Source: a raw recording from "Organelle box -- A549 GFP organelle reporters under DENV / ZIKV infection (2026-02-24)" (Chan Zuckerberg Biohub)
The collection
Live A549 human lung adenocarcinoma cells, each well carrying one GFP-tagged organelle marker, were imaged every 6 h in uninfected, Dengue-virus-infected and Zika-virus-infected wells. It is a general imaging resource; nobody chose this field for what it shows, and it may be uneventful.

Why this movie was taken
It is one of nine fields of the PEX3 marker under Zika virus (well D6); fields of one well may overlap and are not independent replicates. Left panel: GFP-tagged PEX3, a peroxisome marker, as a maximum projection that may not span the whole cell depth, reduced in size, gamma 0.7, with possible saturation. Right panel: label-free phase of the same field, one plane, reconstructed from brightfield. Spinning-disk confocal, 0.352 µm per pixel. There are only 4 frames, at 0, 6, 12 and 18 h after the first; filming began a few hours after virus was added, and the dose is not given. No channel reports which cells are infected. Cells may move, divide or detach unseen between frames. Contrast is fixed; bleaching, drift and focus are not corrected.

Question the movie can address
Do the amount, brightness or arrangement of the PEX3 signal, or the number and appearance of the cells, change over 18 h in a Zika-infected well, and how does this compare with uninfected and Dengue wells?

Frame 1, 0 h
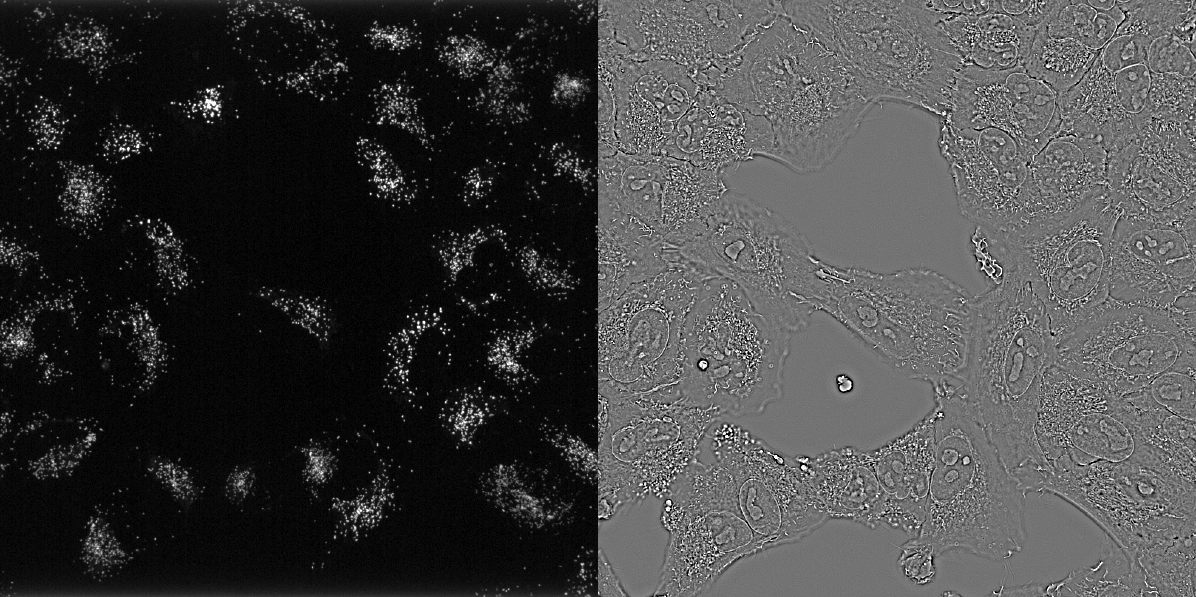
These A549 lung epithelial cells carry GFP on PEX3, a peroxisomal membrane protein. PEX3 docks PEX19, the chaperone that delivers newly made membrane proteins to the peroxisome, so each spot is probably one peroxisome or a small cluster. Peroxisomes shorten very-long-chain fatty acids, start ether-lipid synthesis, handle hydrogen peroxide and host some of the antiviral adaptor MAVS. In other work, Zika-infected astrocytes lost 60-70% of their peroxisomes by 48 h [PMC6678468]. Zika capsid binds PEX19, but in A549 cells a capsid mutant that cannot bind it still reduced peroxisomes, so the mechanism is unsettled [PMC8874546]. The movie can test whether the PEX3 population shrinks, dims or rearranges here.

At this first time point, a few hours after virus was added, the cells look largely healthy. They lie flat and joined in an incomplete sheet, with clear nuclei and nucleoli, and thin lamellae border the cell-free gaps. Each cell holds many separate PEX3 puncta, often gathered on one side of the nucleus and sparse toward the lamellae, as in the cell bridging the central gap. One cell near the top packs its peroxisomes into a tight, bright cluster; this could be ordinary variation. A few small rounded bodies and one rounded, granular cell at the lower gap may be dying cells or debris, but cannot be assigned to Zika. Without an infection marker, this is a starting point rather than an uninfected baseline.

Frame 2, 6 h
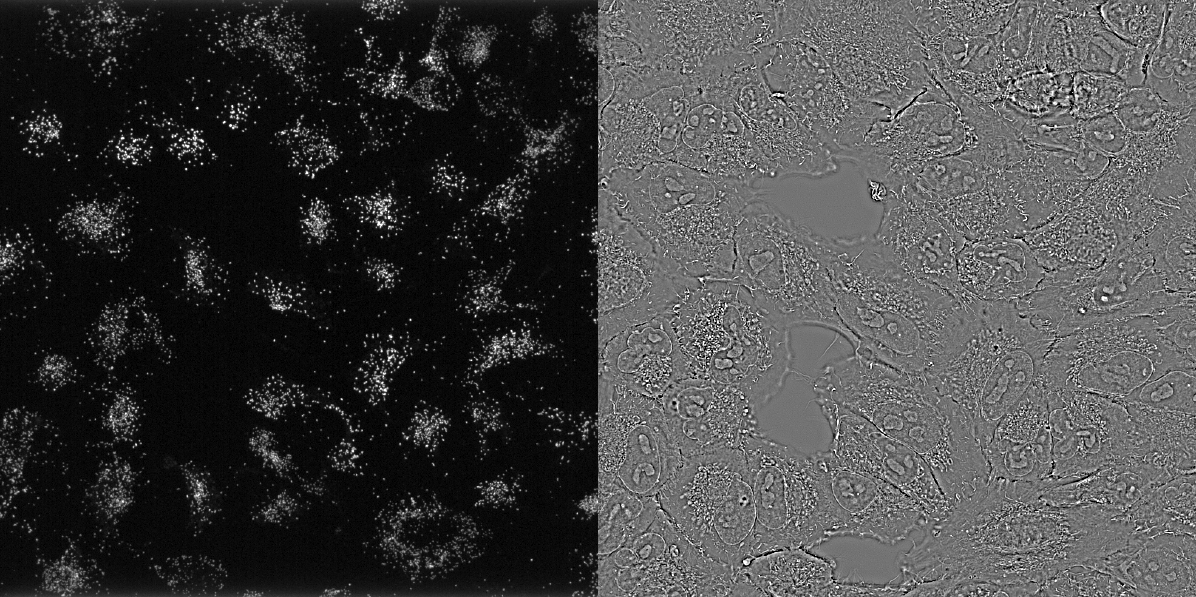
The cells are still closing the sheet, and nothing here yet looks like Zika damage. Over 6 h the cells bordering the gaps have spread and moved inward, cutting open ground from roughly 14% of the field to about 2%: the upper and central gaps have shrunk to small openings, and the lower-right one is largely covered. More nuclei and more PEX3 clusters now fill the field (about 60 against 44), so division probably contributed along with migration, although no division was caught. Two adjoining, thick-edged cells near the upper right could be daughters re-spreading after mitosis, or stressed cells rounding up. One carries a veil of fine PEX3 puncta and the other almost none, which an even mitotic split would not predict.

PEX3 remains in many discrete puncta per cell, similar in brightness to before, with no general loss or shift into the cytosol. Detected puncta rose by nearly a third, so peroxisome number roughly keeps pace with the cells, but infection may be early or limited to a few. Some cells hold compact patches beside the nucleus and others broad arcs around it; across the field this packing is little changed from 0 h. The rounded, granular cell at the lower gap is no longer visible and may have detached or re-spread.

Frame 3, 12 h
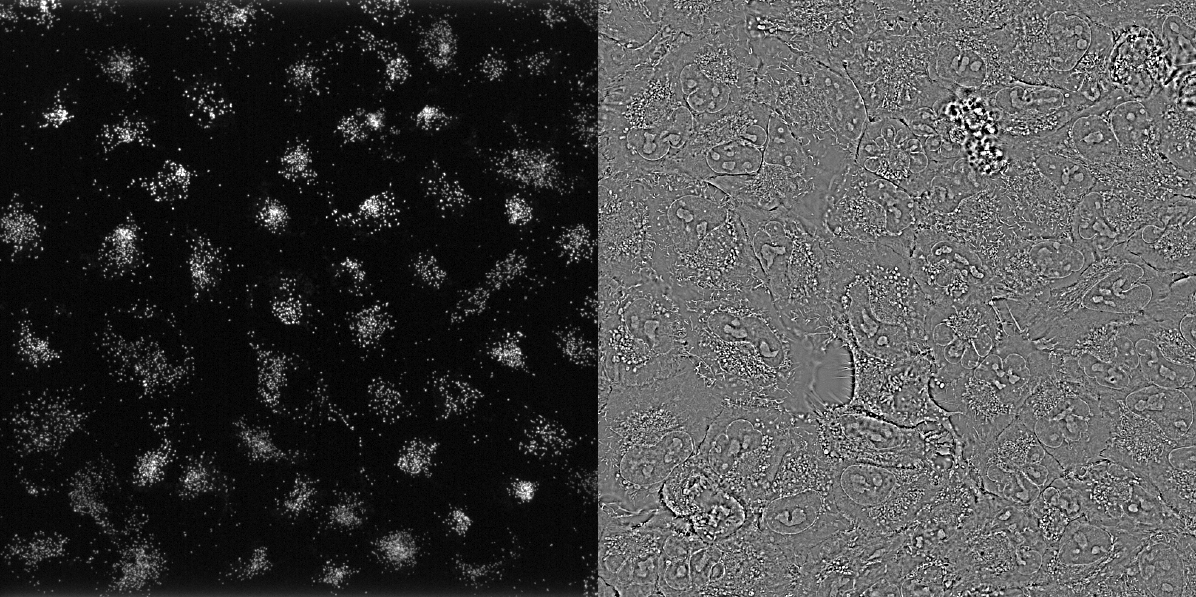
The sheet is now almost closed, but a few cells are dying or under strain. The upper and lower gaps still open at 6 h have been covered, probably by thin lamellae, and only a small opening remains in the centre. The cells on its far side have thick, contracted edges, as if pulling back or rounding, and another thick-edged, rounded pair has appeared at the lower left. Near the upper right, a blebbed, fragmented body looks like an apoptotic cell, and further rounded, granular bodies lie at the corner. Strongly contrasted material in the phase image, mostly these bodies, thick edges and coarse perinuclear granules, has risen from about 1% to 5% of the field. Zika can kill A549 cells, but crowding and ordinary turnover also produce such bodies, so the cause stays open.

PEX3 still marks abundant, discrete puncta without general dimming or a rise in cytosolic haze, which argues against widespread peroxisome loss so far. The typical cell now packs its peroxisomes more tightly: the share of its signal in the densest patch rises from about 35% to 41%, while large flat cells keep dimmer, scattered puncta. Crowding may contribute, since more peroxisomes overlap in projection in a narrower, taller cell. Infection could also pull organelles inward: in other work, most Zika-infected A549 cells had gathered viral replication vesicles on one side of the nucleus, at the microtubule-organizing centre, by 24 h [PMC13288479]. Whether peroxisomes follow is a guess.

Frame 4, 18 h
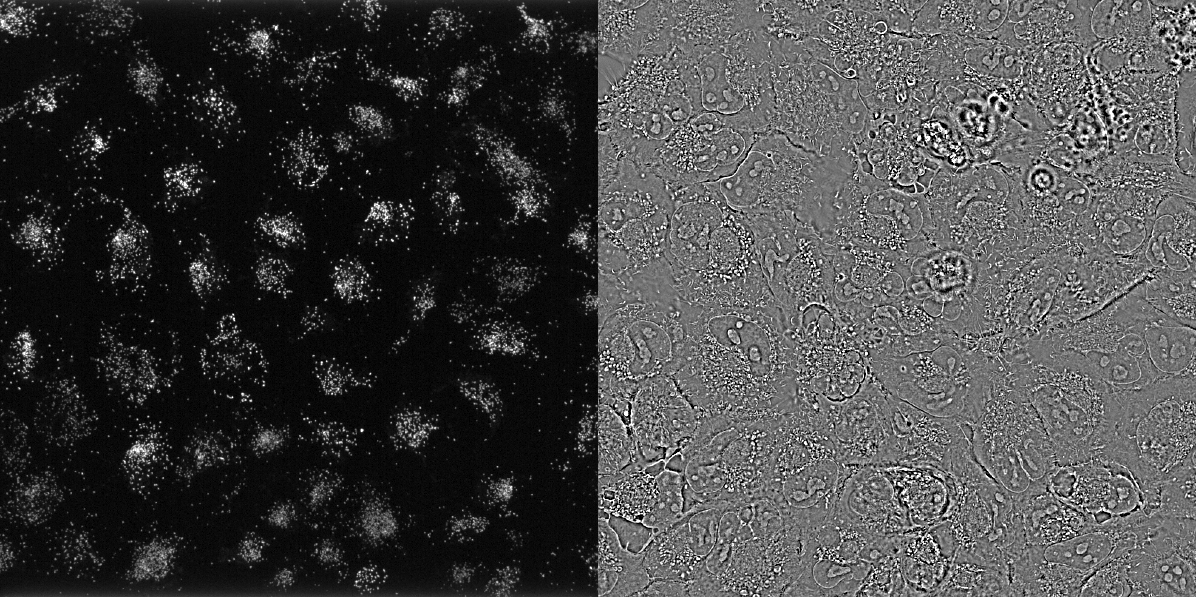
The sheet has sealed its central opening while cell rounding and probable death have spread well beyond one pocket. Near the upper right, several rounded, granular bodies now lie on or among the flat cells, with another nearer the centre; they fit dying cells and fragments, though some may have drifted in. Beside the former opening, one neighbour has flattened, but what is probably the other is now a compact, lobed, dark-edged cell with its PEX3 puncta strung around its rim, so its contraction was not clearly temporary. Other rounded, thick-edged cells stand along the bottom, and angular cell-free clefts have opened between retracting cells at the lower left. This strongly contrasted material, including coarse perinuclear granules, now covers about 11% of the field, up from 5%. Crowding alone is a weaker explanation, because an equally closed uninfected sheet shows about 1%. Zika-induced damage is plausible, and in other work infected A549 cultures began rounding at around 24 h [PMC9431523], but nothing here shows which cells are infected.

PEX3 still labels abundant, discrete puncta, without clear widespread loss or cytosolic release. A few of the tightest knots look looser, yet the typical cell is about as compact as at 12 h, so clustering has levelled off rather than reversed. Hazier patches near the bottom may reflect focus or cell height. Over 18 h, this field shows no strong peroxisome loss; loss confined to infected cells would need infection labelling.

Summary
PEX3 helps newly made membrane proteins dock at peroxisomes, so its GFP puncta report where these organelles lie and whether they persist. At 0 h, A549 cells formed an incomplete sheet, most with many separate peroxisomes gathered around or beside the nucleus. By 6 h they had advanced into the gaps, cutting open ground from roughly 14% to 2% of the field, and more nuclei filled it. Migration and spreading were evident; division probably contributed but was never caught. By 12 h only a small central opening remained, and by 18 h it was sealed, although small clefts had opened at the lower left.

Peroxisomes stayed discrete and abundant throughout. The typical cell packed them more tightly between 6 and 12 h and stayed about as compact at 18 h, though a few knots loosened. Rounded or fragmented bodies, thick-edged contracted cells and coarse perinuclear granules became conspicuous at 12 h and covered about 11% of the field by 18 h. Cell death and strain probably increased, while most of the sheet remained joined and flat.

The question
In this field, detected PEX3 puncta rise by about 31% over 18 h and total signal by about 35%, mostly in the first 6 h, alongside PEX3 clusters (44 to 65, a rough stand-in for cells). Punctum contrast falls only about 7%, and cytosolic haze rises no more than in an uninfected field. Two uninfected fields (separate wells) gained 31% and 83% in puncta, two Dengue fields 11% and 34%, and a second Zika field 4%, where clusters rose only from 31 to 37. Puncta per cluster at 18 h overlap among all conditions (about 32 to 40), so neither virus produces a clear peroxisome loss here. Counts merge touching puncta and would miss loss in a minority of cells. The time window is also short: in Zika-infected astrocytes, peroxin loss was evident by 24 h and a 60-70% fall in peroxisome number was measured at 48 h [PMC6678468].

Cell appearance differs more. Strongly contrasted phase material at 18 h covers about 11% of this field and 6% of the second Zika field, against about 1-2% in the uninfected and Dengue fields, even where those sheets also closed. This fits early Zika damage and argues against crowding alone. However, both Zika fields come from one well, and without an infection marker a well effect cannot be excluded.

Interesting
1. Rounding and probable death begin near the upper right and lower left at 12 h and are widespread by 18 h. The thick-edged pair seen at 6 h lies about 30 µm from the later bodies and cannot be linked to them. This could be spreading infection, local stress or a well effect. Confidence is moderate for increased death, low to moderate for Zika as its cause. Test with envelope or double-stranded RNA staining plus a caspase reporter, with frames every few minutes and replicate wells.

2. Some rounded bodies at 12 and 18 h, including the one nearer the centre, overlap PEX3 patches, while part of the fragmented body at 12 h does not. Dying cells may retain peroxisomes, or the signal may come from cells beneath. Confidence is low, because the projection merges depths. Full confocal stacks with a membrane dye and a peroxisomal matrix marker would separate these.

3. Peroxisomes become more tightly packed in this field (about 33% to 39% of a cluster's signal in its densest patch) and slightly in the second Zika field (33% to 36%). One uninfected field stays flat, the other rises early, and one Dengue field reaches 38%. Zika gathers its replication vesicles on one side of the nucleus in A549 cells [PMC13288479], and peroxisomes might be drawn in with them; cell height is the rival explanation. Confidence is low. Test by co-staining double-stranded RNA, a centrosome marker and PMP70, with cell height measured.

